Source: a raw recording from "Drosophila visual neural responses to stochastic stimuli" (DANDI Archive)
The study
The authors alter ion channel expression in single cell types of the Drosophila motion-detection circuit and ask how the timing of excitatory and inhibitory inputs relates to the speed tuning of the direction-selective T4 (light-edge) and T5 (dark-edge) neurons.

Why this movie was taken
It is one of many recordings comparing manipulated flies with genetic controls, not chosen for what it shows, and may be uneventful. This living female carries RNAi against the calcium channel cacophony in the amacrine cell CT1, an inhibitory input to T4. T4 and T5 express GCaMP6f (brighter when calcium rises), imaged by two-photon in the optic lobe. Left: fluorescence. Right: dF/F against each pixel's 25th percentile in this clip, -41.4% (black) to +517.1% (white). The session included random gratings, but what was shown during this clip and when is not stored. The clip covers 0-59.69 s of a longer recording; 4 raw frames averaged per frame, about 0.31 s apart, assuming 13 Hz (the series header says 3 Hz). Smoothed 1 px, fixed contrast, bleaching uncorrected. Motion correction can leave jumps and black margins; 17 raw frames were moved back. Stripes or uniform flicker are probably stray stimulus light. Scale not recorded; orientation may be rotated or mirrored.

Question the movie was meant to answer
Do T4/T5 calcium signals change during this period of a visual-stimulus session in a fly with CT1 cacophony RNAi, and if so where, when and for how long?

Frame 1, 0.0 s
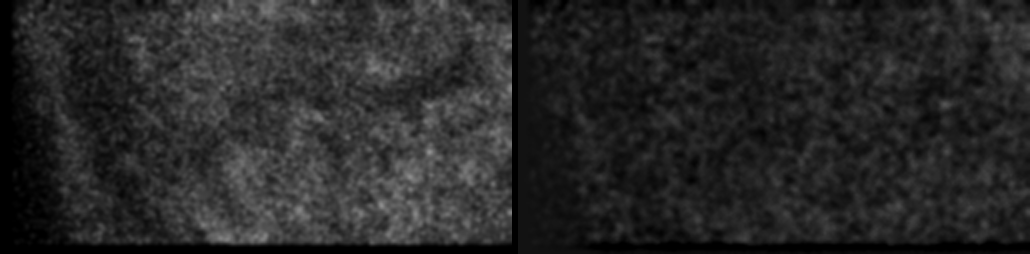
T4 and T5 neurons are the fly's first direction-selective cells for light and dark edges. In the known anatomy, T4 dendrites lie in medulla layer M10 and T5 dendrites in the first lobula layer, while both send axons to four lobula plate layers, one per preferred direction (PMC5582866). Each dendrite compares inputs from neighbouring points in space: excitation and inhibition arriving in the right order produce a large depolarization and calcium entry, which GCaMP6f reports. CT1, a single wide-field GABAergic amacrine cell, contacts the bases of both T4 and T5 dendrites, and supplies a larger share of T5's input than of T4's (PMC6338461). Cacophony is the pore-forming subunit of the presynaptic calcium channel, so its knockdown probably weakens or retimes that inhibition and could shift speed tuning in T4, and in T5 too.

The T4/T5 population is close to rest but not fully settled: dF/F averages about a quarter above baseline, spread evenly. GCaMP fluorescence is diffuse through neuropil of merged fine processes, with darker bands that probably separate layers or contain few labelled processes; I cannot assign them. No coherent patch or band stands out, so the fine grain is best read as photon noise. Quiet neurons could mean no moving stimulus or an ineffective one; this frame cannot say which.

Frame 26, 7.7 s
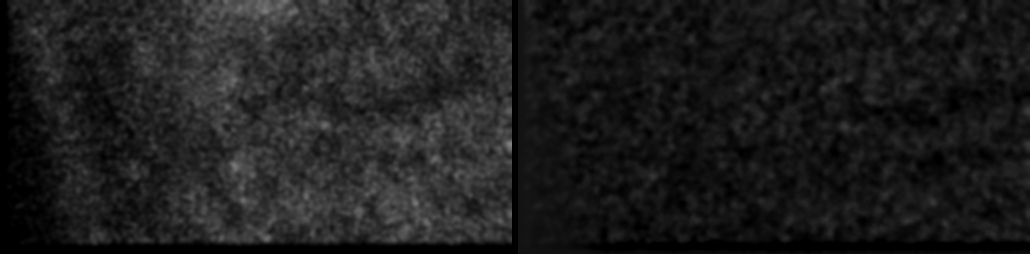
The T4/T5 population settles and then stays quiet. GCaMP fluorescence rises slightly across the whole neuropil at 0.3 s, to an average of about 40% above baseline, falls mostly within the first 1.5 s, and is level from about 2.5 s.

A fading calcium signal could do this, since GCaMP6f in other neurons decays over hundreds of milliseconds. Possible sources are an earlier visual response or a brief reaction to the laser and scanning starting. Bleaching alone would not give the initial rise. However, the change is broad and follows no layer or band, so stray light or a small shift of the tissue would explain it equally well.

No patch or layer then rises and persists: the bright points in the close-up change place from moment to moment, as photon noise would. The lack of a response here does not test the CT1 cacophony knockdown, because whether a moving stimulus was shown is unknown.

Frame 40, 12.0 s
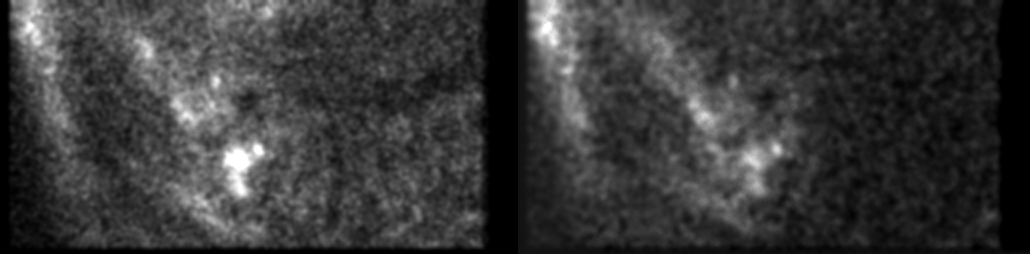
T4/T5 neurons leave rest and respond one group after another, very probably because a visual stimulus has begun. At 8.3 s the neuropil is quiet. By 9.2 s a bent process and several thin fibres brighten, and a curved strand peaks near 10 s and fades over about 2 s. At 11.4 s a compact patch flares. By 11.7 s it has spread into an oblique band while the upper end of the outer band lights. By 12.0 s the signal has moved to the inner end of that oblique band and on into a cluster beyond it, which rises from background to about 220% dF/F.

This ordered spread fits a moving edge driving neighbouring columns in turn. A diffuse rise that includes tissue-free margins also begins at 9.2 s, as extra stray light from a brightening screen would cause, so the edge may be a light one. Other flies of the data set, both CT1-knockdown and control, respond in the same seconds, which points to a shared timed stimulus.

The resting texture in quiet tissue is still in place at 12.0 s, so a new focal plane is not needed to explain the pattern. Nothing here isolates the CT1 knockdown.

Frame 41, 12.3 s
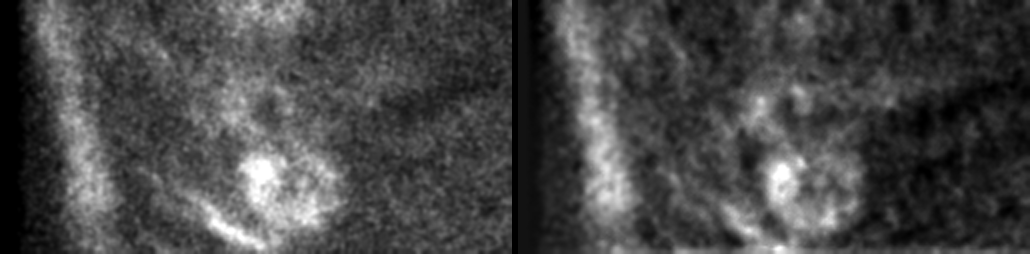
The T4/T5 response advances on two fronts at once. The outer band's peak travels from its upper end toward its lower end, so that most of its length glows. The oblique second band fades behind the front, and the cluster now forms one side of a rounded, mottled patch that has just lit up beside it. The curved strand next to the cluster is bright too.

An edge crossing the visual field would do this: the same points in space are represented in more than one neuropil, so a retinotopic wave should run through each of them together. The fading is not too fast for calcium. The second band falls from about 215% dF/F at 11.7 s to 80% here, and the cluster has lost only about a quarter of its signal, which suits GCaMP6f decay over several hundred milliseconds.

The tissue is displaced in this frame by about 3% of the field width, which makes dF/F less exact along sharp edges and could hide some change of depth. It is too small to move the peak along the outer band or to create the patch by sideways shift.

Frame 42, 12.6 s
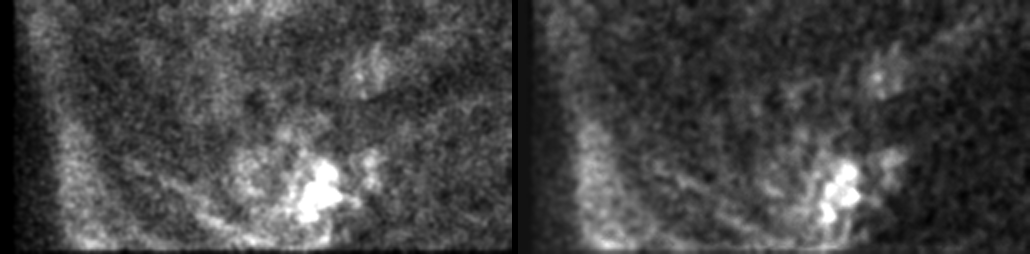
The T4/T5 signal reaches the far side of the mottled patch, where several compact, rounded spots are now very bright, above 300% dF/F on average, with fainter patches beyond them. The cluster on the near side still holds about half its peak and is fading, and the peak in the outer band has moved further toward its lower end.

A few neighbouring arbors have therefore been driven strongly as the older ones decay, as a moving edge reaching the next visual location would do. The spots are bright in raw fluorescence too, so a low baseline alone does not produce them. The near-side cluster falls from roughly 220 to 170 to 120% dF/F in successive frames since 12.0 s, an ordinary rate for GCaMP6f.

Quiet tissue elsewhere keeps its resting texture with an offset of about 1% of the field width. Small focus changes may alter the shapes of the spots, but a travelling calcium response explains the ordered change better than brain movement does.

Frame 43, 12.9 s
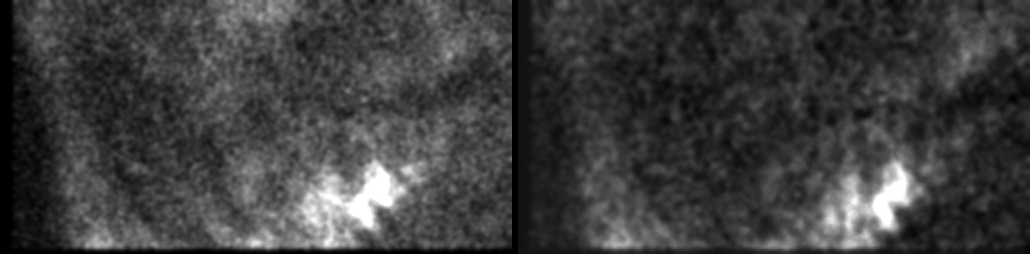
The T4/T5 response keeps advancing in the same direction, and the rest of the neuropil dims behind it. The rounded spots have given way to a bright, kinked group of processes just beyond them, strong in raw fluorescence as well as dF/F, while fainter parallel streaks remain where the spots were. Signal at the spots' place has fallen by about 40% in 0.3 s and is still near 200% dF/F. The outer band's last signal now sits at its lower end, and the short strand and mottled patch have nearly gone.

Streaks left at the former spots are probably GCaMP6f decaying in neurites whose neighbours are now being driven, as an edge crossing adjacent visual locations would produce. The outer band loses signal in the same order along its length, rather than all at once, so both neuropils carry the same wave. The tissue remains close to its resting position. Small depth changes could still contribute to the kinked outline, so I trust the order of recruitment more than the shape of any one process.

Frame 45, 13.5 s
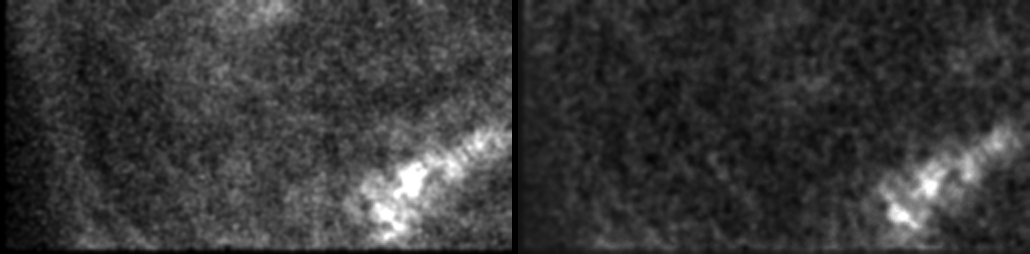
The T4/T5 response now extends as a beaded strip along what is probably one neuropil layer, while its earlier points weaken. At 13.2 s the kinked process gives way to a tight group of very bright spots just beyond it. A fainter patch in separate neuropil, first raised at 12.6 s, has moved outward alongside and fades by 13.5 s. By then the spots have dimmed to two main foci, and a line of beads runs from them to the edge of the field, where signal rises from about 60 to 200% dF/F in 0.3 s.

Successive columns driven by a moving edge would produce this advance along a layer, with GCaMP6f decaying behind it. The rest of the neuropil has returned toward its diffuse level and the tissue stays within about 1% of the field width of its resting position. Brain movement may add small changes of shape, but it does not account for a front that has moved one way, frame after frame, since 12.0 s.

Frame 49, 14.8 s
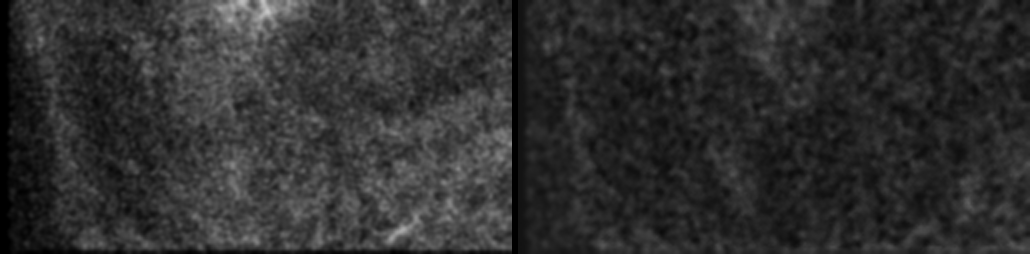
The T4/T5 response finishes its advance along the strip and dies away. At 13.8 s the two former foci have dimmed and the strongest signal, near 290% dF/F, sits at the field edge. That patch falls to about 150% at 14.2 s and 70% at 14.5 s, and is nearly gone by 14.8 s. A thin process near the strip's start fades more slowly and stays in place.

This is what a moving edge would probably produce: neighbouring columns driven in turn, each losing calcium once the edge has passed. The front took about 1.5 s to travel from the mottled patch to the edge, and the response may have continued outside the field. A halving about every 0.3 s suits GCaMP6f.

The diffuse level does not return to its early value. It stays raised by a nearly equal amount in bright, dim and tissue-free parts of the image, so it is probably stray light from a screen left brighter, which would make the passing edge a light one.

The patch at the upper border is bright in raw fluorescence but only weakly raised in dF/F, so it mostly reflects high resting fluorescence.

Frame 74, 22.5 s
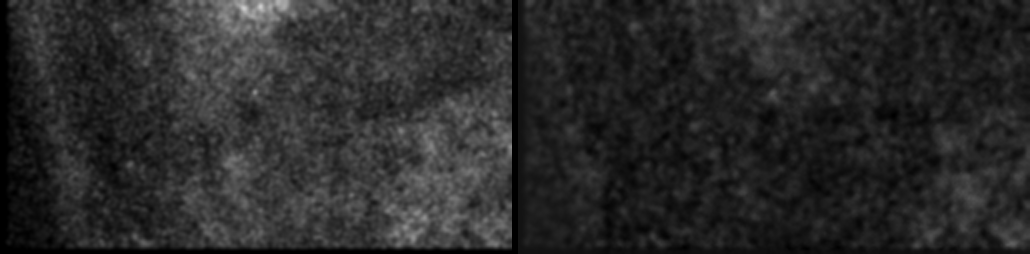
The T4/T5 population stays near rest after the travelling response, interrupted by brief, weaker brightenings. At 15.7-16.0 s the upper end of the outer band and a short central strand rise together, fading by about 16.6 s. At 19.4 s a small focus appears near the curved layer. By 20.0 s it trails parallel streaks, and the outer band's upper end and an arched central process have returned in nearly the same form as at 16.0 s. The upper patch then brightens at 20.9 s, and most of this has gone by 21.2 s. At 22.5 s only faint mottling remains.

The same neurites may be driven again, since a fall within about a second suits GCaMP6f. However, these distant structures rise together rather than in sequence, and the margins shift slightly at both times, so a small, recurring change of focal plane could contribute. Unlike the earlier response, nothing travels along a layer.

The diffuse level remains raised throughout, including outside the tissue, which is more likely stray light from a bright screen than sustained calcium. None of this shows an effect of the CT1 knockdown.

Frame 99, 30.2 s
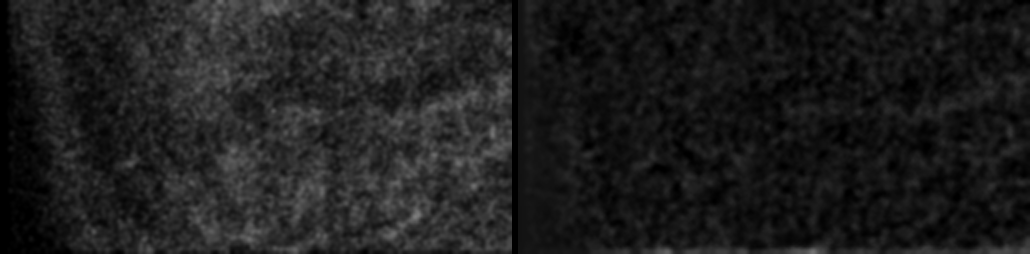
T4/T5 neurons repeat the travelling response of 12 s along the same path. At 23.7-24.0 s straight oblique neurites are raised. At 24.3 s the same cluster lights up as at 12.0 s, with foci at the upper border. The rounded mottled patch follows at 24.6 s, a compact group on its far side at 24.9 s, scattered processes beyond it at 25.5 s, and the strip to the field edge at 25.8-26.2 s. All is largely gone by 26.5 s and the neuropil is quiet by 30.2 s.

A second edge moving the same way would recruit the same columns in this order, again in about 1.5 s. This recurrence makes brain movement an unlikely cause of either response; the tissue shifts by only about 1% of the field width.

Two things differ. The outer band stays silent, and the stray background falls back to its early level, as a screen turned dark by a dark edge would do. The strip therefore probably carries both T4 and T5 signals, and the outer band T4 alone, perhaps their dendrites. The quiet afterwards says nothing about the CT1 knockdown.

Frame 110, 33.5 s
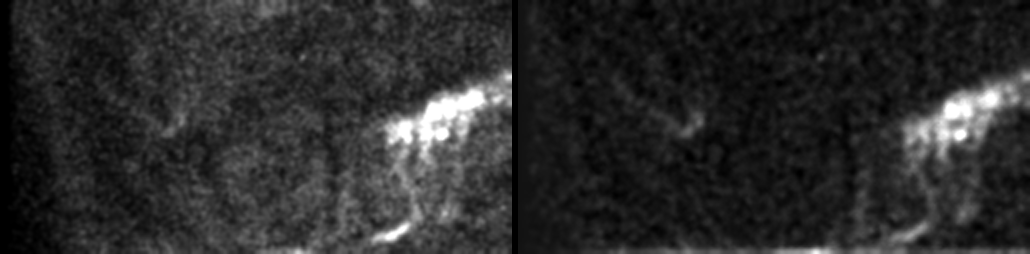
T4/T5 neurons respond strongly again after about 5 s of quiet, now beginning at the field edge. The neuropil stays near rest until 32.6 s. At 32.9 s a short stretch of layer at the edge and a thin fibre running toward a lower process brighten. By 33.5 s the layer is very bright and beaded, near 300% dF/F on average and above 500% in spots, and it has spread inward, with several fibres leaving it.

The layer's outline was faintly visible at rest in the same place, so calcium entry explains this better than a new focal plane. It lies just above, and parallel to, the strip that responded at 12-14 and 24-26 s, and its signal spreads the opposite way. Neighbouring layers preferring opposite directions are a hallmark of the lobula plate, where front-to-back and back-to-front cells end in layers 1 and 2 (PMC5582866). These are therefore probably T4/T5 axon terminals driven by an edge in the reverse direction, with their linking neurites below.

The bent process first seen at 9.2 s also returns. Any CT1 effect remains unknown.

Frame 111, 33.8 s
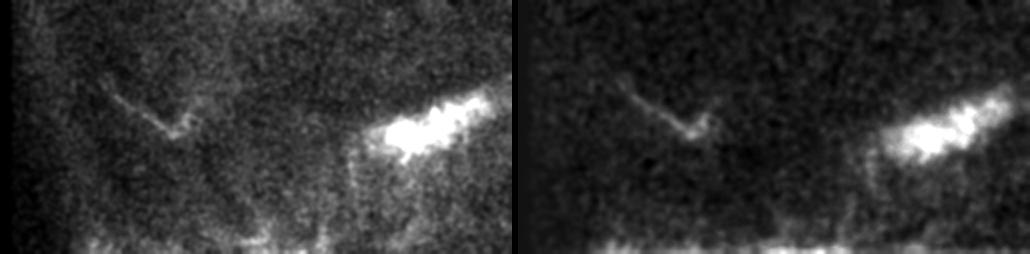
The T4/T5 response stays strong in the same layer, but its peak moves inward from the field edge. The beads of 33.5 s now form a broad, saturated core farther in, while the stretch nearest the edge falls from about 290 to 200% dF/F. Neighbouring columns recruited as an edge passes, with GCaMP6f decaying behind, would give this.

The fibres below the layer follow the same order. The lowest process, under the outer part, has lost about half its signal since 33.5 s, while fibres farther in strengthen and new signal appears along the lower border farther inward still. They are therefore probably neurites of the columns now being driven, active in turn like the layer above them, rather than tissue brought in by a new focal plane.

The bent process in distant neuropil keeps its corner in place and brightens along a longer arm, so one sideways shift of the whole tissue does not explain these changes. The resting texture is offset by only about 1% of the field width. A slight change in depth could still alter the core's fine texture.

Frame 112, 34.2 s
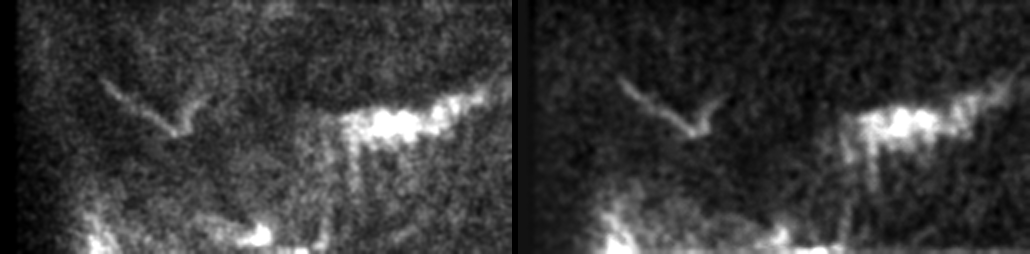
The active T4/T5 stretch keeps moving inward along the layer, away from the field edge. The saturated core narrows to two foci nearer the inner end, the inner end itself brightens, and the outer part dims into separate short columns. This is the order expected if a moving edge drives neighbouring columns in turn, with calcium falling behind it over several hundred milliseconds.

Fibres descending from the inner end strengthen as the outer ones weaken, so the linking neurites probably follow the same wave.

The bent process keeps its corner in place while its second arm lengthens, and two patches near the lower border become very bright, one of them at the lower end of the outer band, with diffuse signal around them. The outer band lit in the first response of this clip too, so it may be starting again from its opposite end. The stray background is also rising once more, as a brightening screen would cause. Brain movement of about 1% of the field width may add to the layer's thinner outline.

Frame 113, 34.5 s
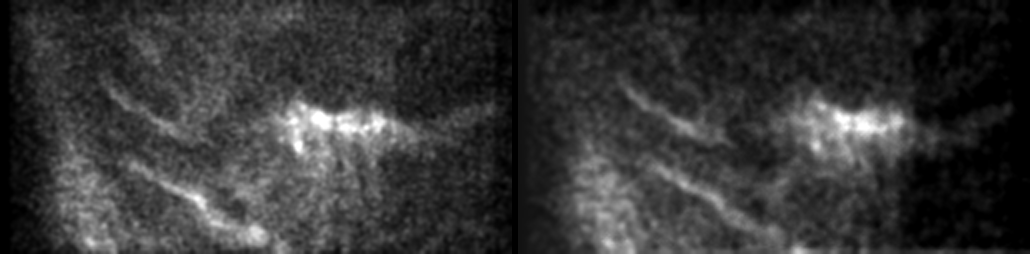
The T4/T5 response continues inward along the layer, recruiting columns that were nearly quiet at 34.2 s. Bright beads extend past the previous inner end, where dF/F rises from about 30 to 250%, with short processes below them, while the old core weakens. A passing edge would give this order. The outer stretch is darkened abruptly along a straight line because part of that image is missing from this frame, so its loss is not a measure of calcium decay.

In distant neuropil a long oblique neurite brightens, from about 60 to 140% dF/F on average in 0.3 s. It lies where the curved strand rose at 9.5-10.5 s, so it is probably the same structure driven again. The signal at the lower end of the outer band also begins to climb along it.

The bent process loses its second arm in this frame, and the tissue is offset by a little over 1% of the field width, so a small depth change may be acting there. The layer, the oblique neurite and the outer band all change in the order seen for a travelling response, and calcium is the better reading for them.

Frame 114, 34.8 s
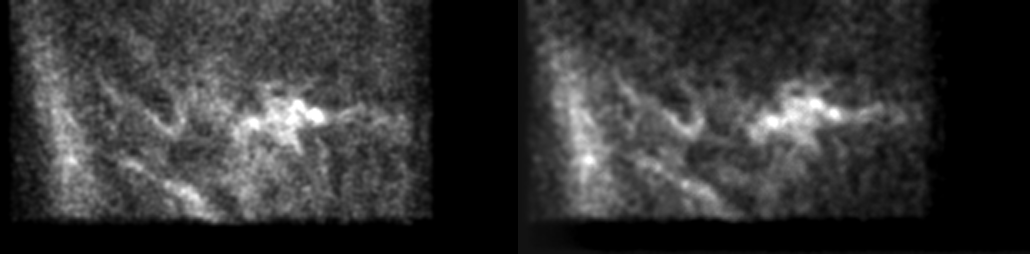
The T4/T5 response continues inward along the layer. Strong calcium signal, above 300% dF/F, now fills a stretch that was only just lit at 34.5 s, with a bright bead near its inner end, while the old core has thinned to two foci and a faint tail. The front has taken about 1.3 s to come this far from the field edge, close to the pace of the earlier responses in the other direction. Columns driven in turn by a moving edge remain the best reading.

The wide black margins are image lost when a displaced frame was put back, and the tissue still in view matches its resting position. The outermost layer cannot be judged, and the weak tail could be decaying signal.

The outer band now glows along most of its length, its peak having climbed from the lower end at 34.2 s to the middle. This reverses the order seen at 11.7-12.9 s, as it should if the edge now moves the other way. A neuropil that responds to both directions would suit a dendritic layer, where cells of all preferences mix, better than a lobula plate layer.

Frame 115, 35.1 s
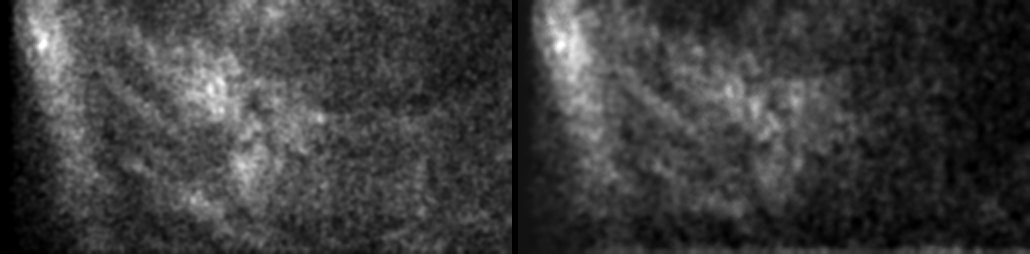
The T4/T5 response leaves the bright layer and moves on into neuropil farther inward. The stretch that peaked at 34.8 s falls from about 320 to 140% dF/F, a halving in 0.3 s like that at the field edge after 13.8 s, so ordinary GCaMP6f decay can explain it and no change of plane is required.

Two diffuse, mottled patches now occupy neuropil inward of and below the former core. They lie beyond the layer's inner end, on the path the front has been following, and are probably the next columns to be driven, though I cannot tell which layer they belong to. The oblique neurites and the bent process are fading in place.

The outer band stays bright and its peak climbs again, from the middle toward the upper end. This continues the orderly movement begun at 34.2 s, which a tilted focal plane would hardly produce in step with the layer. The tissue is offset by about 1% of the field width, so movement may blur these shapes without causing the sequence.

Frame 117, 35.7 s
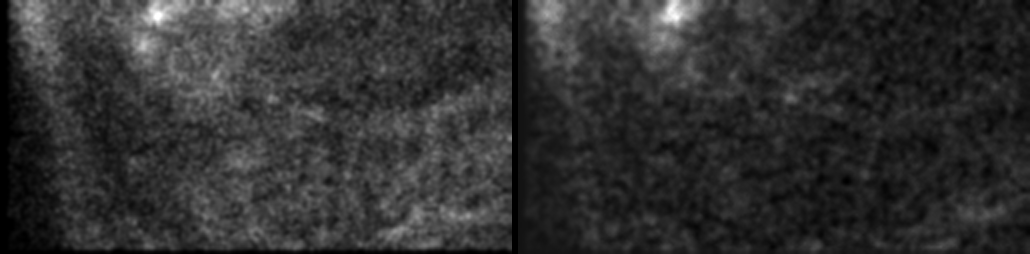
The T4/T5 response reaches the end of its path and fades. Over about 0.6 s the mottled patches and oblique neurites dim in place. The outer band empties from its lower end, so that only its upper tip is left, and a small group of processes at the upper border brightens from about 170% dF/F at 35.4 s to more than 320% here.

The new foci lie at the innermost end of the sequence and light last, so they are probably the final columns the moving edge reaches within this view. They are bright in both raw fluorescence and dF/F, while the broader patch beside them is bright but barely raised and is mostly resting fluorescence.

The quiet tissue matches its resting position and texture well, and the curved boundary and streaks near the lower border are visible at low dF/F. The diffuse background is raised again, outside the tissue as well, as it was after the first response, which would suit a screen left bright by a light edge. The strong layer is by now close to that raised background.

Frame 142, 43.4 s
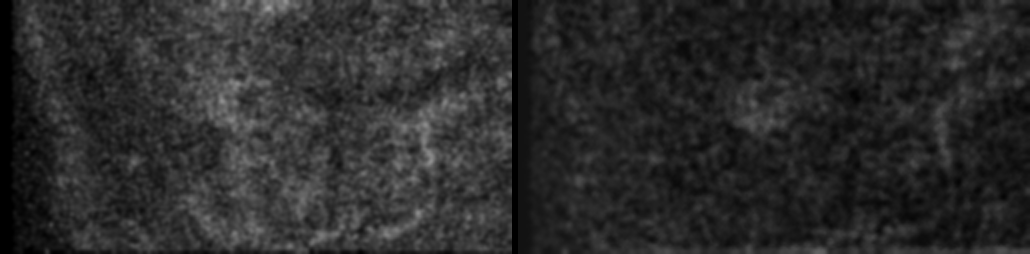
T4/T5 neurons settle back toward rest and show no strong response for the next several seconds. The upper foci fall slowly, from about 320% dF/F at 35.7 s to 185% at 36.9 s and 100% at 38.2 s, without clearly moving. That is slower than the decay in the layer, so calcium there probably outlasts the edge, in neurites that are cleared or driven differently. The broader patch beside them stays visible at low dF/F, supporting resting fluorescence.

A short process in the lower far corner peaks near 38 s, weakens by 39.4 s and disappears by 40.9 s. A thin process then appears near the curved boundary at about 41.2 s, and is longer at 43.4 s, when a diffuse central patch also returns after a weak showing at 39.4-40.9 s. These signals are low and slow, so they could be weak calcium activity, but gradual drift in depth would explain them as well.

The diffuse background stays raised by much the same amount in and out of the tissue, so it is probably stray screen light. The quiet does not test the CT1 knockdown.

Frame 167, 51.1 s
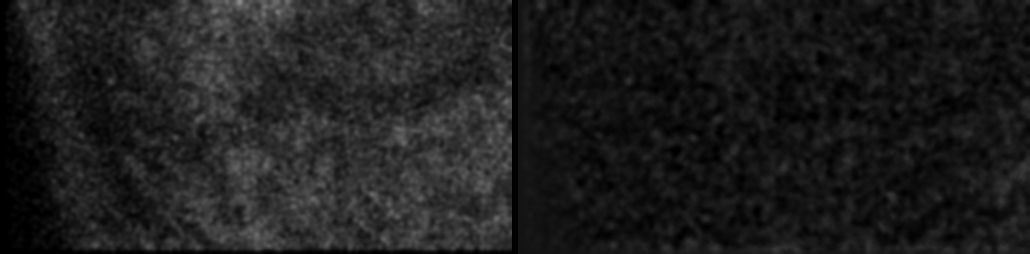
T4/T5 neurons first repeat a weak pattern and then send another travelling response inward along the curved layer. At 43.7-44.3 s the arched central process and the outer band's upper end rise together, as near 16 and 20 s, and fade by 44.9 s. At 45.2-45.5 s beads light at the field edge in the layer active at 33 s, with short columns below. The peak then moves inward, reaching a compact focus at the layer's inner end at 46.8 s. Foci at the upper border light in turn from 46.8 to 47.7 s as parallel oblique neurites rise, and all fade by about 50 s.

The order and pace match 33.5-34.8 s, so an edge moving in that direction has probably passed again. This time the outer band stays silent and the stray background falls to its early level, as at 24-26 s, which suits a dark edge. The layer would then carry both T4 and T5 signals. The upper foci and oblique neurites, prominent with this kind of edge, could belong to T5; that is a guess.

Any CT1 effect remains unknown.

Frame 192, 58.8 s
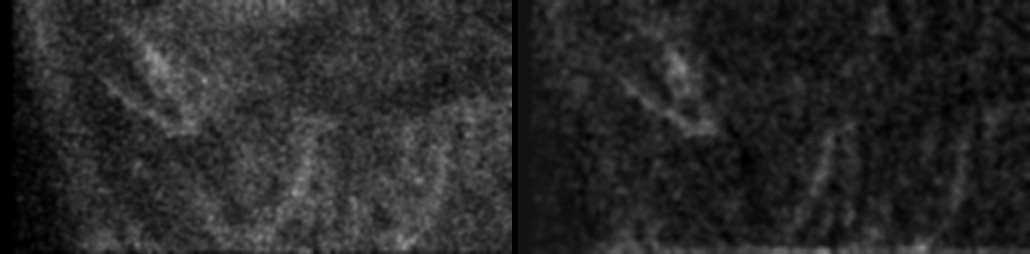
T4/T5 neurons stay at rest for about 6 s and then begin a new response. Calcium in the curved layer does not change before 57.5 s: at 53.5 and 56.3 s its outline looks sharper for a single frame, but its average signal is unchanged, so a slight shift of a resting boundary is the better reading.

At 57.8 s the bent process and a short process near the lower border brighten together. By 58.5 s the bent process is clear and curved neurites running from the layer toward the lower border have joined it. At 58.8 s a mottled patch lights inside the bend. The bent process has the place and shape it had at 9.2 s and 33.5-34.8 s, so it is probably the same structure active again.

At 9 and 33 s its return accompanied a rising stray background, and a slight rise is visible now, so another light edge is probably beginning to move. Quiet tissue stays within about 1% of the field width of its resting position, which makes a new depth less likely. No CT1 effect can be inferred.

